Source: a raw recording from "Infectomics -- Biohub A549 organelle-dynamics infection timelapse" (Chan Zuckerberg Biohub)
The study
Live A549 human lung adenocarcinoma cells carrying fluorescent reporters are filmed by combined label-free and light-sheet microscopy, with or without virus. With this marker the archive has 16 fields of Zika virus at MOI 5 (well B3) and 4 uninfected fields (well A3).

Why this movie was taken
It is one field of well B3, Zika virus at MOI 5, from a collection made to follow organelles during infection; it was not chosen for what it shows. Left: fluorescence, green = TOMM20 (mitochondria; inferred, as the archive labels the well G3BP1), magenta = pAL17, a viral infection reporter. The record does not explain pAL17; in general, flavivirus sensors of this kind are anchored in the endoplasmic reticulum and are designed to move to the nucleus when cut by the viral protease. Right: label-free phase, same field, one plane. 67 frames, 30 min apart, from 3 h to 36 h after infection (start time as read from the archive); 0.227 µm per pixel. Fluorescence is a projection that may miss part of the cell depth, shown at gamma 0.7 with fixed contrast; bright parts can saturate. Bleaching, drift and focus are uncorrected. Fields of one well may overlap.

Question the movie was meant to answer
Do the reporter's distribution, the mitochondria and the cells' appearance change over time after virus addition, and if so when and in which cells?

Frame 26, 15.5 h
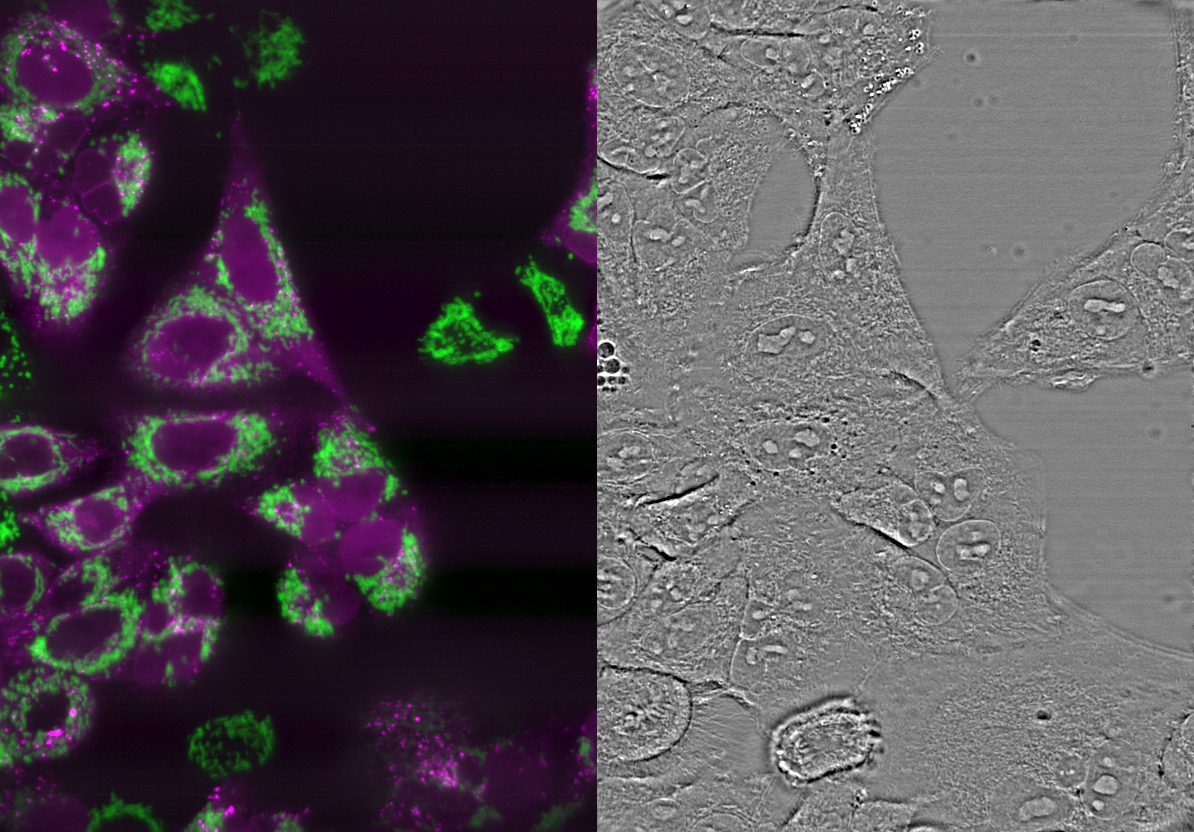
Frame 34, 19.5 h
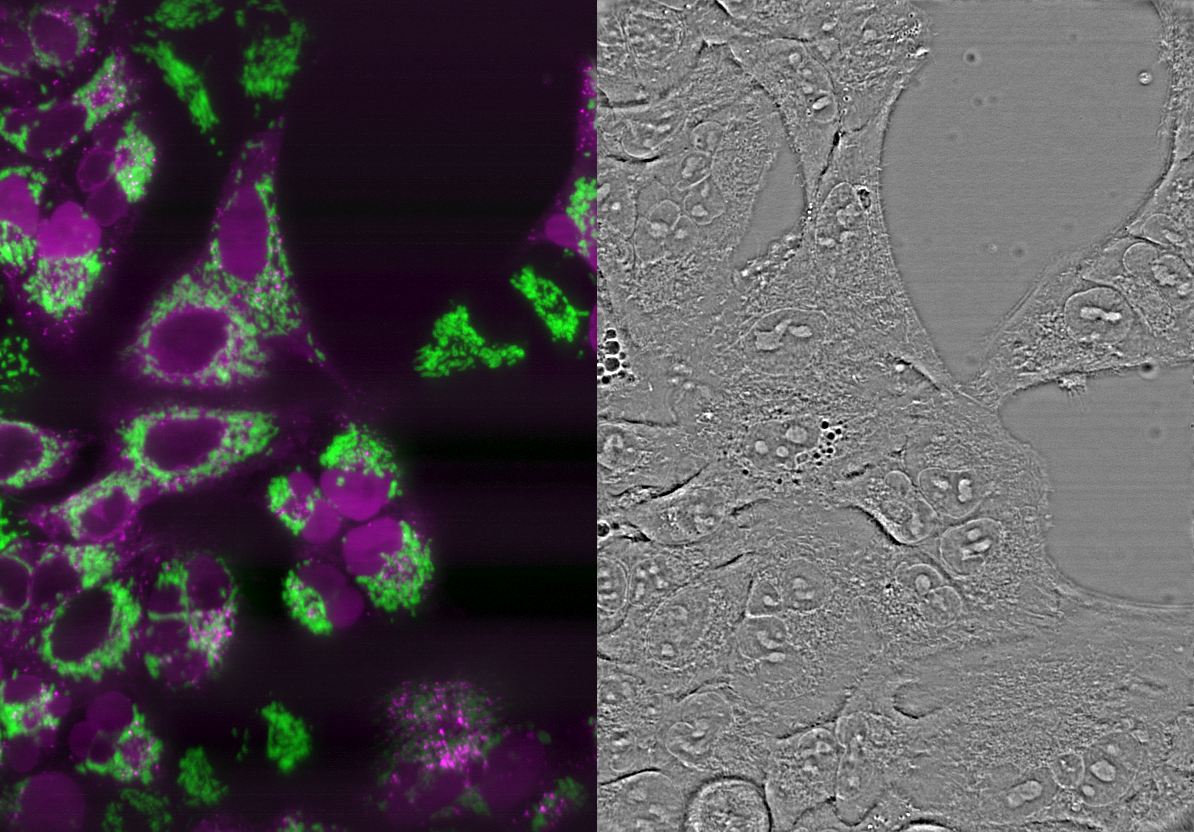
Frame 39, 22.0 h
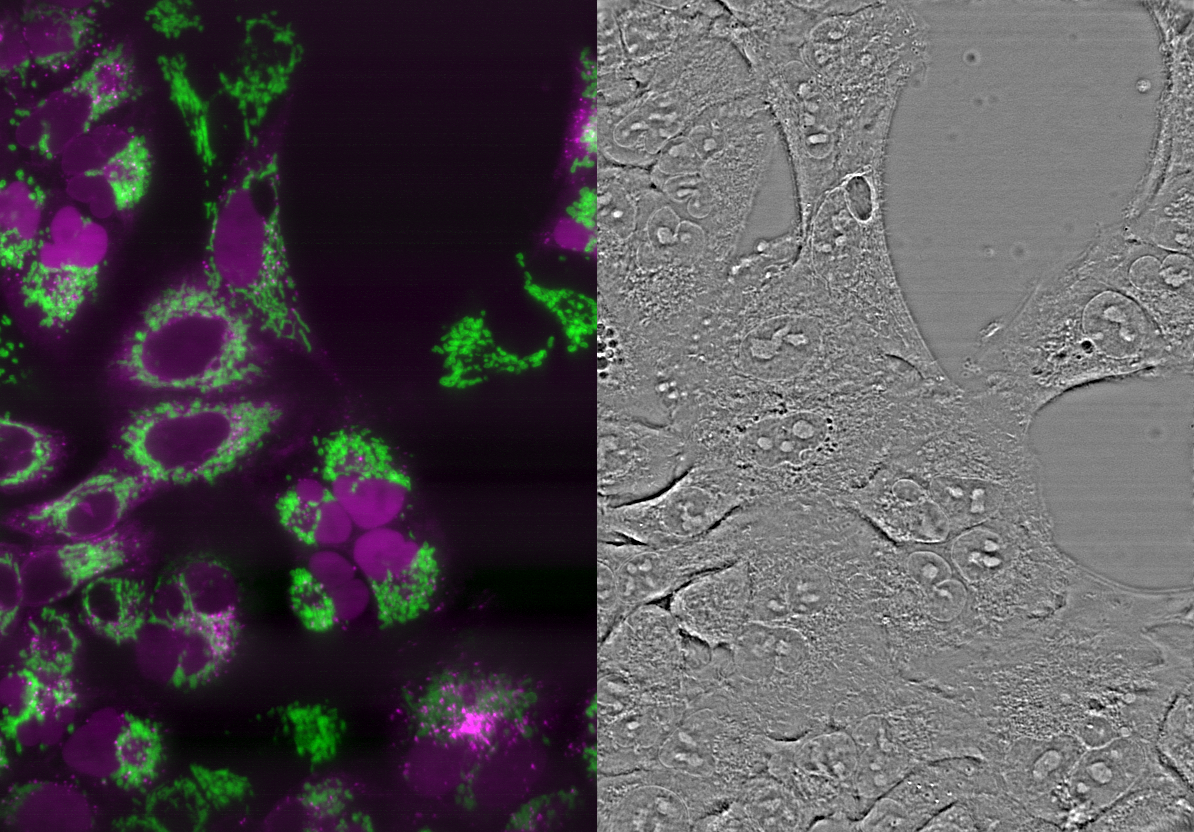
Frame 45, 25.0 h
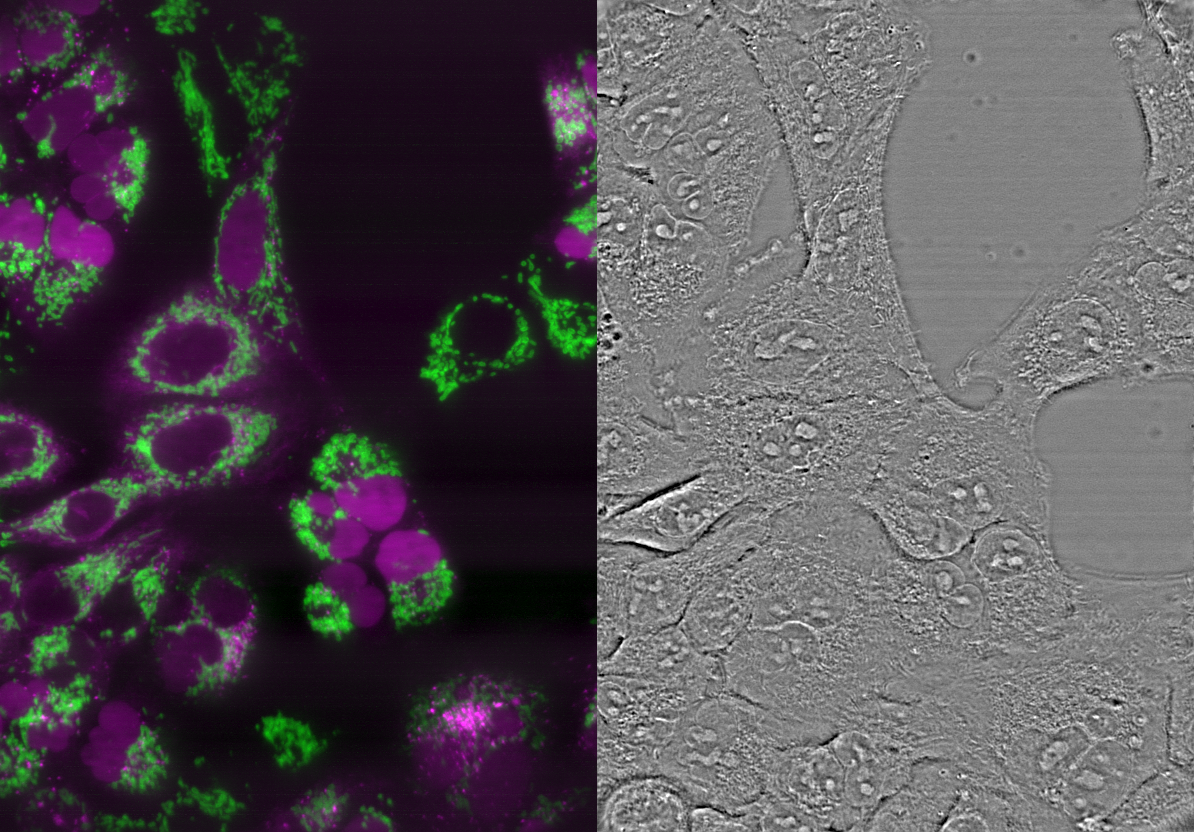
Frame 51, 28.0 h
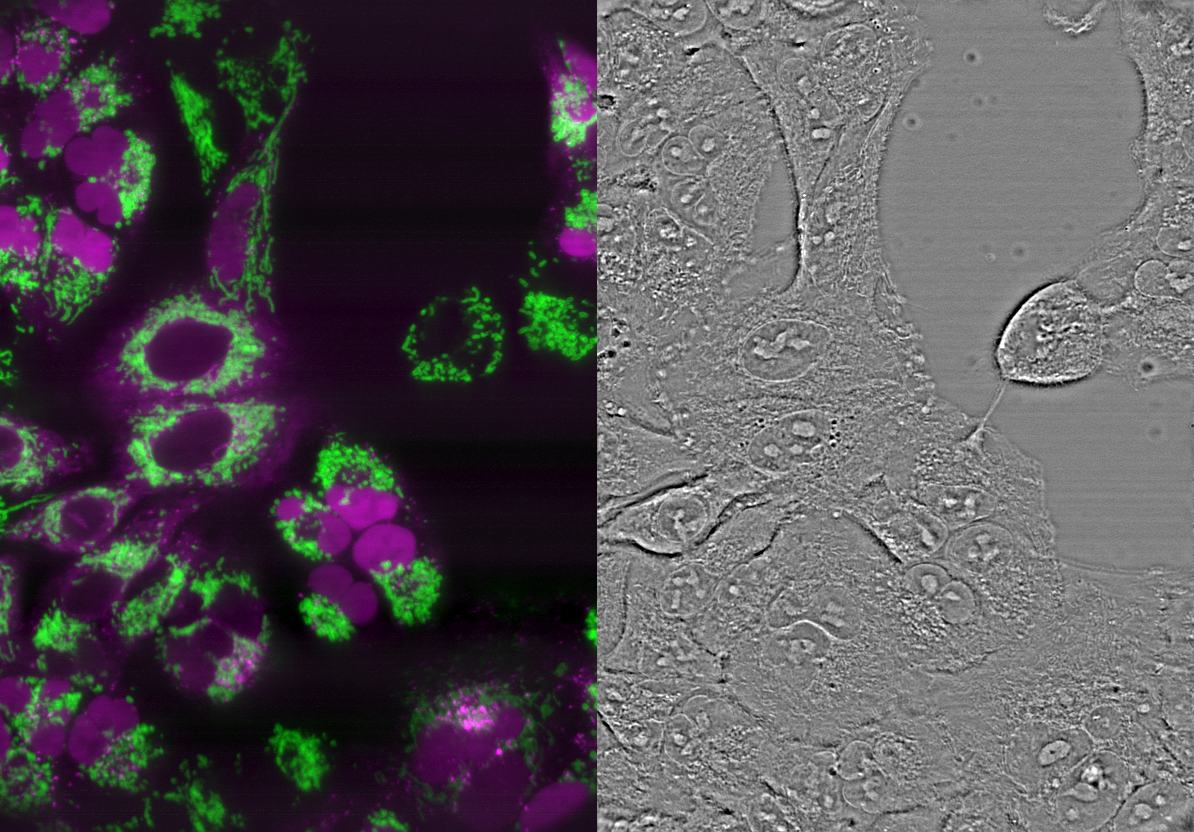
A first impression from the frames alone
A fine pAL17 line persists inside a dim nucleus for most of the movie. From roughly 15.5-19 h the nucleus carries a slanted wedge or streak of pAL17, which by about 27-35 h is a short sharp line, while the rest of the nucleus stays dim. If the uncut reporter is ER-anchored, a nuclear-envelope fold (nucleoplasmic reticulum) formed as the nucleus re-assembled after mitosis is the simplest explanation. Its survival for many hours in a cell that does not switch suggests a stable fold. An intranuclear rod of aggregated reporter, or ER lying in a groove above the nucleus, is also possible.

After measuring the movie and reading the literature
A lasting fold-like line in a daughter nucleus
After one cell divided, a dent in its re-forming nucleus became a bright wedge that slowly narrowed to a line lasting to the end of the film; a similar wedge appeared in one uninfected daughter cell, so this is probably ordinary nuclear folding and does not require Zika virus.

What cannot be tested comes first. There is no z-stack, lamin label or membrane label, so an envelope fold is inferred, and no connection between line and rim is visible late. A projection can place a surface groove inside the nuclear outline. It is unlikely to have created the line itself, because the separate single-plane phase channel shows a line at the same place and angle in 19 of 19 frames from 49 to 67, brighter than all six placebo positions in 15 of 19.

The observation stands for one nucleus. In the cell that divides at about 10 h, one daughter re-forms a kidney-shaped nucleus at 10.5 h around a dent filled with granular cytoplasm. By about 15 h the dent has become a triangle within the rim as seen in 2D, and it then lasts to 36 h. In all 33 frames from 20 to 36 h it could be tracked: it narrows from about 2.2 to 1.25 um, keeps a length near 3.8 um and a steady angle, and moves with the nucleus. Frames 26-34 rest on inspection. TOMM20 is not enriched, so it is not a mitochondrion.

One measurement goes against a simple pocket of cytoplasm: the wedge is 1.28 times as bright as nearby cytoplasm, above it in 33 of 33 frames. Packed ER membrane would fit, but so would an aggregate. I raise the aggregate to 0.12; the continuous passage from open dent to wedge still favours a fold (0.8).

Virus is not required for the form. Of nine uninfected daughters followed by eye, not randomly chosen, three kept an intranuclear figure to the last frame, and one of these is a wedge like the target. Five kept none, and one had a line for a few hours. Their longest persistence, about 11 h, is shorter than the target's, so whether infection alters frequency or duration is untested. Two older lines in infected-well nuclei were lost around division, as an envelope structure should be.

The closest account I opened, a review, attributes to Fricker et al. (1997) the proposal that invaginations remain from envelope reassembly, and to Broers et al. (1999) live imaging in which they were highly stable. They can also form in interphase. The archive has no paper. What remains is a clear single-cell example of a known structure, with its narrowing measured. The cause of dent and narrowing is untested. Score low.

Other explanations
1) Groove on the upper or lower nuclear surface (within the fold family): about 0.25. The phase plane shows line, rim and nucleoli together, which mildly favours depth within the nucleus, but does not exclude a groove. 2) Intranuclear aggregate or rod of reporter: about 0.12, raised because the wedge outshines cytoplasm in 33/33 frames; against it, continuous origin from an open dent, gradual narrowing, and loss of other lines around division. 3) Intranuclear ER or membrane remnant without connection to the rim: about 0.06. 4) Mitochondrion or independently moving tubule above the nucleus: below 0.02. 5) Zika as requirement: about 0.03, given the uninfected wedge (1 of 9); an effect on frequency or persistence is untested. 6) Stripe, display or projection artefact: below 0.01 for the line's existence, since it is seen in a separate phase channel.

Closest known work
Nearest opened: PMC9243388 (passages), a review. It reports that Fricker et al. 1997 proposed channels from incomplete resolution of invaginations during envelope reassembly, and that Broers et al. 1999 found invaginations highly stable in interphase by long-term imaging of GFP-lamins. Same: proposed origin and stability. Differs: those used membrane and lamin markers; here one A549 daughter is followed from dent to narrowing line with an ER-type reporter. Left as new: only this single-cell time course and the constant-length narrowing, not a new principle. PMC5547041 (opened, passages): invaginations can also form in interphase without mitosis. PMC4350100 (abstract only): YB-1 loss gives lobulated nuclei after faulty reassembly. PMC9640912 (opened, only the abstract returned): flavivirus protease-dependent ER reporter. PMC2132565 not available.

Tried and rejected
Automatic segmentation caught cytoplasm in about a third of frames; its failed frames (among them 24, 29-33, 40, 42, 44, 48, 61) are not used. Tracking in most of frames 26-34 failed and is not used. The uninfected wedge measurement caught variable regions, with TOMM20 not consistently low, and is not used as evidence of mitochondrial exclusion there. The earlier statement that the wedge is as bright as cytoplasm was dropped: a stricter band shows 1.28x. The sister of the target leaves the field in part and has no similar wedge in the visible part. An infected daughter after the frame-18 division became lobed without a lasting line. No random count of infected versus uninfected daughters was made.

